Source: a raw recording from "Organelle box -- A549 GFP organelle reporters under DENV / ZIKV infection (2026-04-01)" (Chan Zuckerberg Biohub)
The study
Live A549 human lung adenocarcinoma cells, each well carrying one GFP-tagged organelle marker (SEC61B, TOMM20, EEA1 or CLTA), were imaged in 3D on a spinning-disk confocal in uninfected, Dengue-virus and Zika-virus wells, two wells per condition.

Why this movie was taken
It is one of 17 Dengue fields with the EEA1 marker (wells C3, C4), part of a collection for comparing organelles across conditions; it was not chosen for what it shows. This field is from well C3. Left: GFP-EEA1, a marker for early endosomes, as a maximum projection that may not span the cells' whole depth, reduced in size, gamma 0.7, brightest parts may saturate. Right: label-free phase of the same field, one plane, reconstructed from brightfield. Scale 0.352 µm per pixel. Only 4 frames, at 0, 6, 12 and 18 h after the first; filming began a few hours after virus was added, exact delay and dose not given. No channel reports which cells are infected. Cells can move, divide or detach unseen between frames. Contrast is fixed across the set; bleaching, drift and focus are uncorrected.

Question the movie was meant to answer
Over 18 h in a Dengue-virus well, do the EEA1 signal's distribution and brightness, and the cells' number and shape, change or stay the same, and does any difference stand out from uninfected and Zika fields?

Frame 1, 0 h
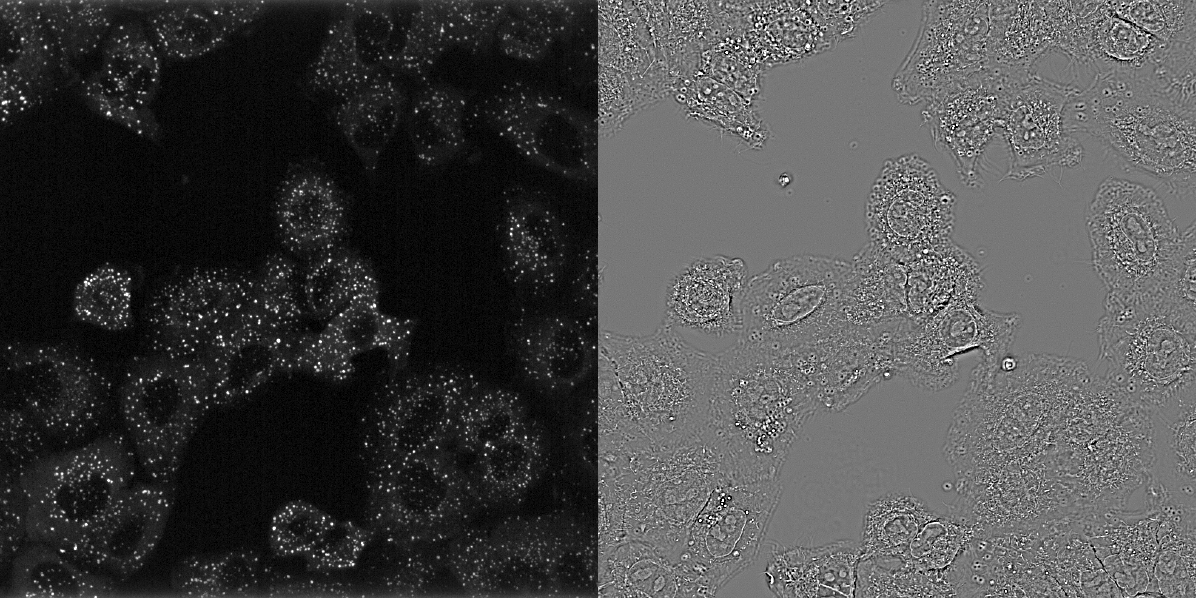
These A549 cells are continually taking in membrane and cargo through early endosomes, the sorting stations from which receptors recycle to the surface or move on toward lysosomes. EEA1 docks on these organelles by binding Rab5-GTP and the lipid PI3P, and tethers incoming vesicles so they can fuse; a second pool stays in the cytosol. In other work, Dengue virus typically enters by clathrin-mediated endocytosis and passes through these compartments before acid-triggered fusion, then replicates on ER membranes. With filming starting hours after virus was added, much of the first entry has probably passed, so the movie mainly tests whether endosomes and cells hold up during later infection.

For now the endosomal system looks dispersed and intact: EEA1 marks many separate puncta throughout the cytoplasm over a faint cytosolic haze, largely sparing the nuclei, with no general collapse into perinuclear clusters. Brightness varies between cells, and the compact ones look densest, perhaps because their thicker bodies stack more endosomes in the projection, although expression may also differ. Most cells are spread in islands separated by open substrate, with nuclei visible in phase; a few are rounder or carry coarse granules. Neither feature identifies infection, so this is an early reference point, not an uninfected baseline.

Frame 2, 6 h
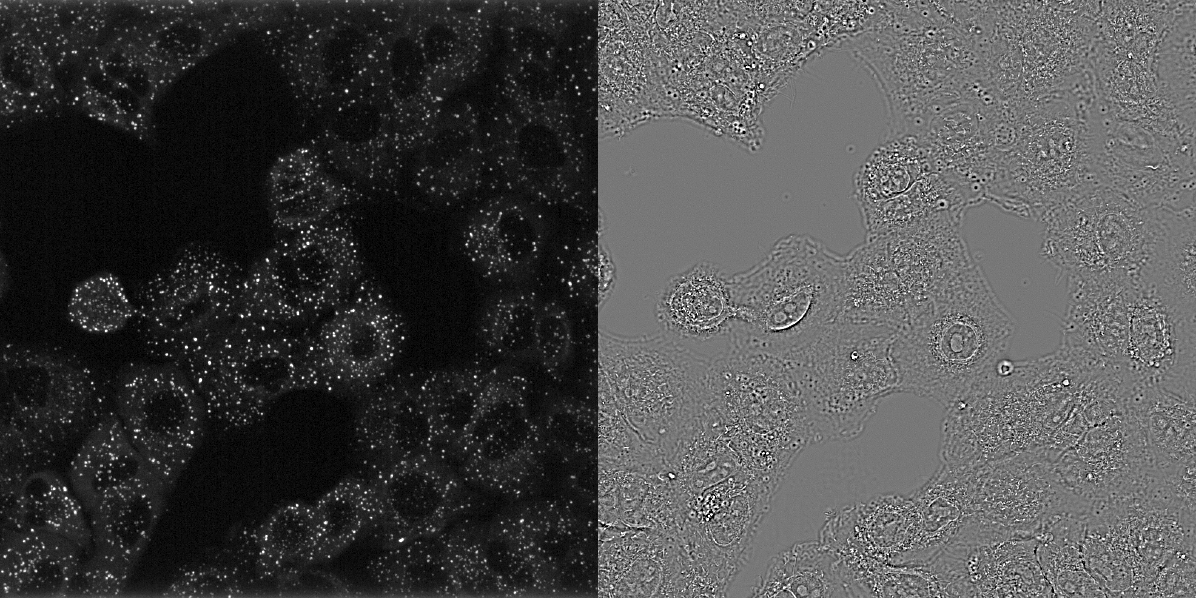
The cells are still spreading and moving, and bare substrate falls from about 27% to 18% of the field. In the upper right, separate cells and islands have joined into a nearly continuous, flat sheet, and the gap beside the central island has narrowed. Actin-driven lamellipodia probably do most of this. Growth and division may add area: at the island's top, where one dense cell with one clear nucleus sat, two bodies now meet at a sharp straight border. They may be daughters of an unseen division, though a neighbour could have moved in. There is no widespread rounding or loss. The compact cell left of the central island keeps a round body but now reaches its neighbour through a narrow bridge, so it is making contact, not detaching.

Endosomes spread with the cytoplasm they occupy. EEA1 remains in discrete puncta around dark nuclei, sparser and dimmer in the upper-right cells than in the central island, but that difference was already there at the start. Flattening has therefore not clearly dimmed them, and cell thickness, expression or endosome load could set it. Where a pointed cell edged the central island, a broader, rounder cell now has puncta ringing its nucleus. One right-hand cell keeps most of its puncta on one side of its nucleus, an asymmetry already present at the start. Early-endosome identity and dispersal therefore seem preserved, with no clear Dengue-specific change.

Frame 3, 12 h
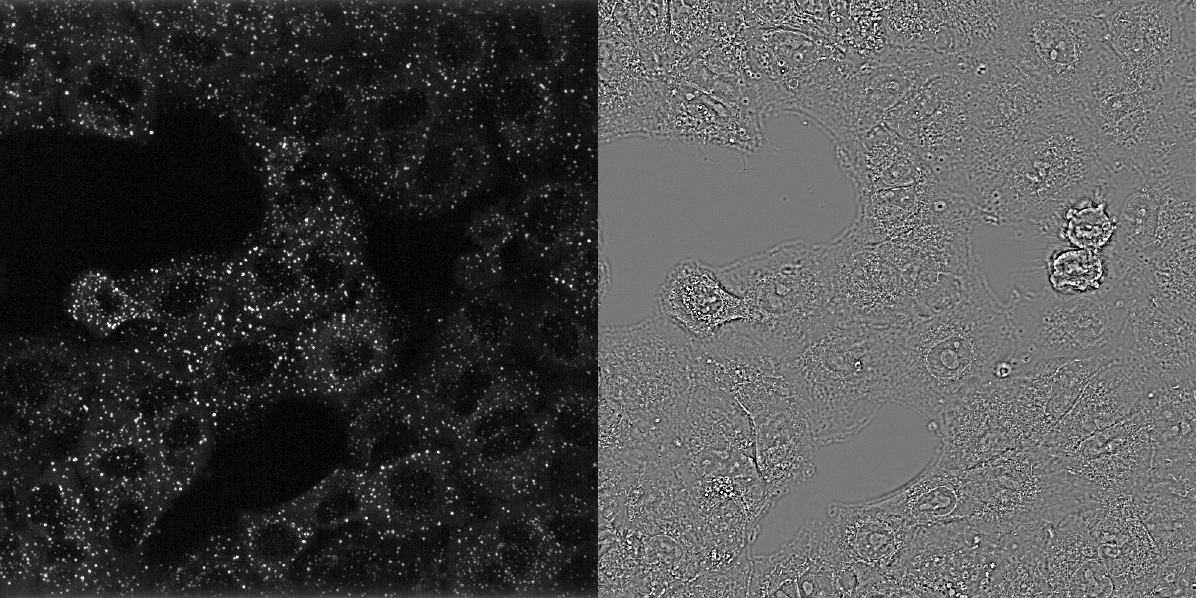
The monolayer keeps filling in, leaving about 12% of the field bare, and one right-hand cell has probably just divided. Where the cell with one-sided puncta sat beside the gap, two similar-sized, rounded, knobbly cells now touch, with fine fibers, probably retraction fibers, running toward the gap. They look like daughters in or just after cytokinesis, when cortical actomyosin tension rounds cells and can drive blebbing. Two detaching or dying neighbours remain possible. Both carry EEA1 puncta, about a dozen resolved in each, so early endosomes appear to have been shared between them.

Cells along the upper edge have advanced over bare substrate, and the right-hand gap has shrunk by more than half. The compact cell left of the central island has become angular, and its narrow bridge has widened into a taper toward its neighbour, so its rounding was not a step toward loss. At the island's top, the two bodies on either side of the straight border have flattened and now run into the upper-right sheet.

Elsewhere EEA1 remains on dispersed puncta around dark nuclei, without swelling, clustering or broad dimming. Dengue has therefore produced no evident endosomal disruption or widespread cell loss so far, although which cells are infected remains unknown.

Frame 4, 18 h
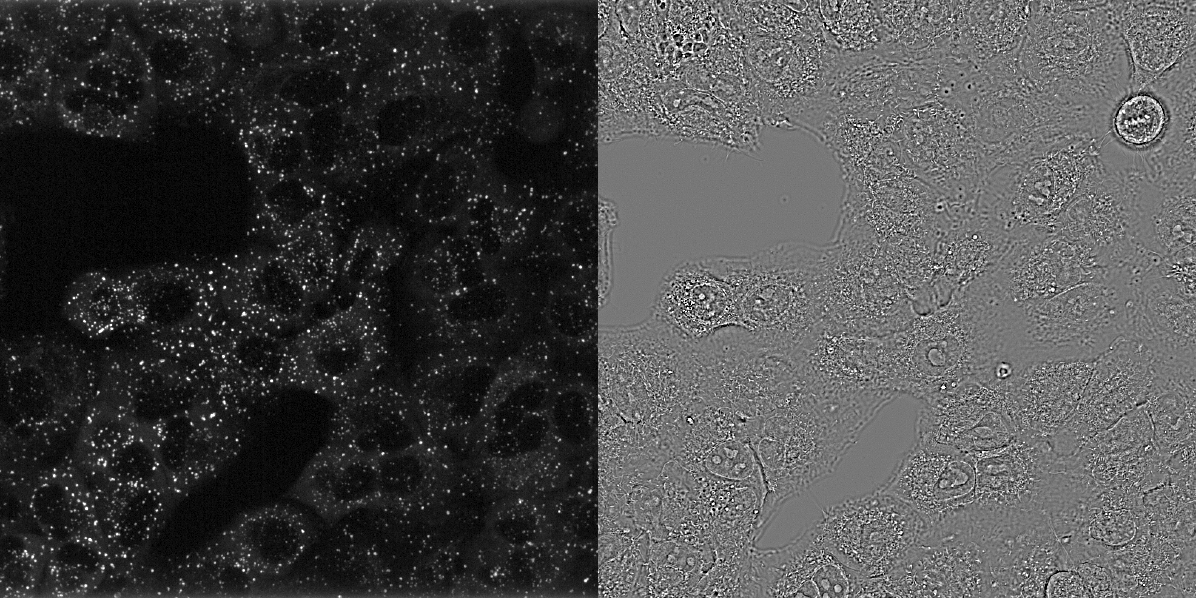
The two knobbly cells have probably finished dividing and respread: flat, granular cells with EEA1 puncta now occupy their place. This favors the earlier cytokinesis reading over death, although the six-hour step leaves their identities uncertain. Another cell, at upper right, has become smooth and spherical, about 18 µm across, beside a tapering neighbor. A bar of dense granules crosses its middle, probably a metaphase plate, so it is most likely in mitosis. Its EEA1 is a diffuse glow with only about three distinct puncta, perhaps because the rounded body lies partly outside the projection or because some EEA1 has left endosomes.

The right-hand gap has now closed under thin, EEA1-poor cytoplasm, and the lower gap has shrunk by about a third, while the large upper-left gap has barely narrowed. A compact cell with puncta around its nucleus borders the central one. The formerly tapering left-hand cell sits broadly against its neighbor. One upper-left cell contains large vacuole-like bodies, several micrometers wide and without obvious EEA1 rims, so they are not clearly enlarged early endosomes, and their cause is unknown.

Across 18 h, early endosomes remain mostly dispersed and the cells largely attached. EEA1 brightness per cell area stays within about 4% of its start. Dengue produces no clear field-wide disruption here, but specificity requires the uninfected and Zika fields.

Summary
A549 cells sort incoming membrane and cargo in early endosomes, where EEA1 binds Rab5-GTP and PI3P and helps vesicles tether and fuse. Dengue typically enters through this pathway, fusing mainly from late endosomes within minutes [PMC2592694], and later replicates on ER membranes. At 0 h the cells formed separated islands, with EEA1 on many dispersed puncta around dark nuclei. By 6 h spreading had joined the upper-right islands into a flat sheet; its puncta were sparser and dimmer than in the central island, as they already were at 0 h. By 12 h the sheet had filled further, and two touching, knobbly cells appeared beside the right-hand gap, probably daughters finishing division. At 18 h flat cells occupied that place and the gap had closed, while another cell at upper right was spherical with a plate-like bar, probably in metaphase. The left-hand compact cell was rounded at 0 h, bridged narrowly to its neighbour at 6 h, tapered at 12 h and lay broadly against it at 18 h. Throughout, early endosomes stayed punctate and dispersed, with no field-wide clustering, swelling or collapse.

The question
The movie answers most of this within the field. EEA1 distribution is broadly stable: puncta surround the nuclei in all four frames. Mean EEA1 signal per cell area stays within about 4% of its start, with no clear dimming as upper-right cells flatten. Cell shape changes more clearly: cells flatten and bare substrate falls from about 27% to 10%, with mitotic-like rounding at 12 and 18 h limited to a few cells. Cell number probably rises, from roughly 35 to the high 40s of nuclei by eye, with some nuclei ambiguous; division, migration and loss can go unseen between frames. Compared with two uninfected, one Zika and two other Dengue fields, nothing stands out: all keep dispersed puncta and fill in. At 18 h the mean signal in this field lies within the uninfected range. Its puncta density is about 15% lower than theirs, but the other well's Dengue field matches them, so this is not a Dengue effect on this evidence. So few fields, with different crowding and unmarked infection, cannot exclude a small or cell-specific effect.

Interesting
1. At 18 h one upper-left cell contains clustered, vacuole-like bodies without obvious EEA1 rims. They could be swollen late endosomes or lysosomes, macropinosomes, dilated ER or lipid droplets. The structures are clear, their identity uncertain; vesicle-laden cells of a more granular look also occur in uninfected wells, so a Dengue link is unsupported. LAMP1, ER and lipid-droplet labels with viral-antigen staining in the same cells would test this.

2. The probable metaphase cell at 18 h shows a diffuse EEA1 glow with about three puncta, whereas the knobbly pair at 12 h had about a dozen each, and a dividing-looking pair in a Zika field also kept many. EEA1 may partly leave endosomes in early mitosis and return by cytokinesis, or the projection may miss much of a tall cell. In U2OS cells, Rab5 endosomes on the metaphase spindle carry less EEA1 than those in the surrounding cytoplasm [PMC6163544]. Confidence is low. Full-depth stacks every few minutes with DNA and PI3P markers would decide.

3. The compact left-hand cell keeps densely packed, bright puncta through all four frames despite changing shape. This suggests a lasting difference in expression, endosome load or thickness. Its persistence is fairly sure, the cause is not. Volume-normalised puncta counts, endogenous EEA1 staining and cargo uptake would separate these.

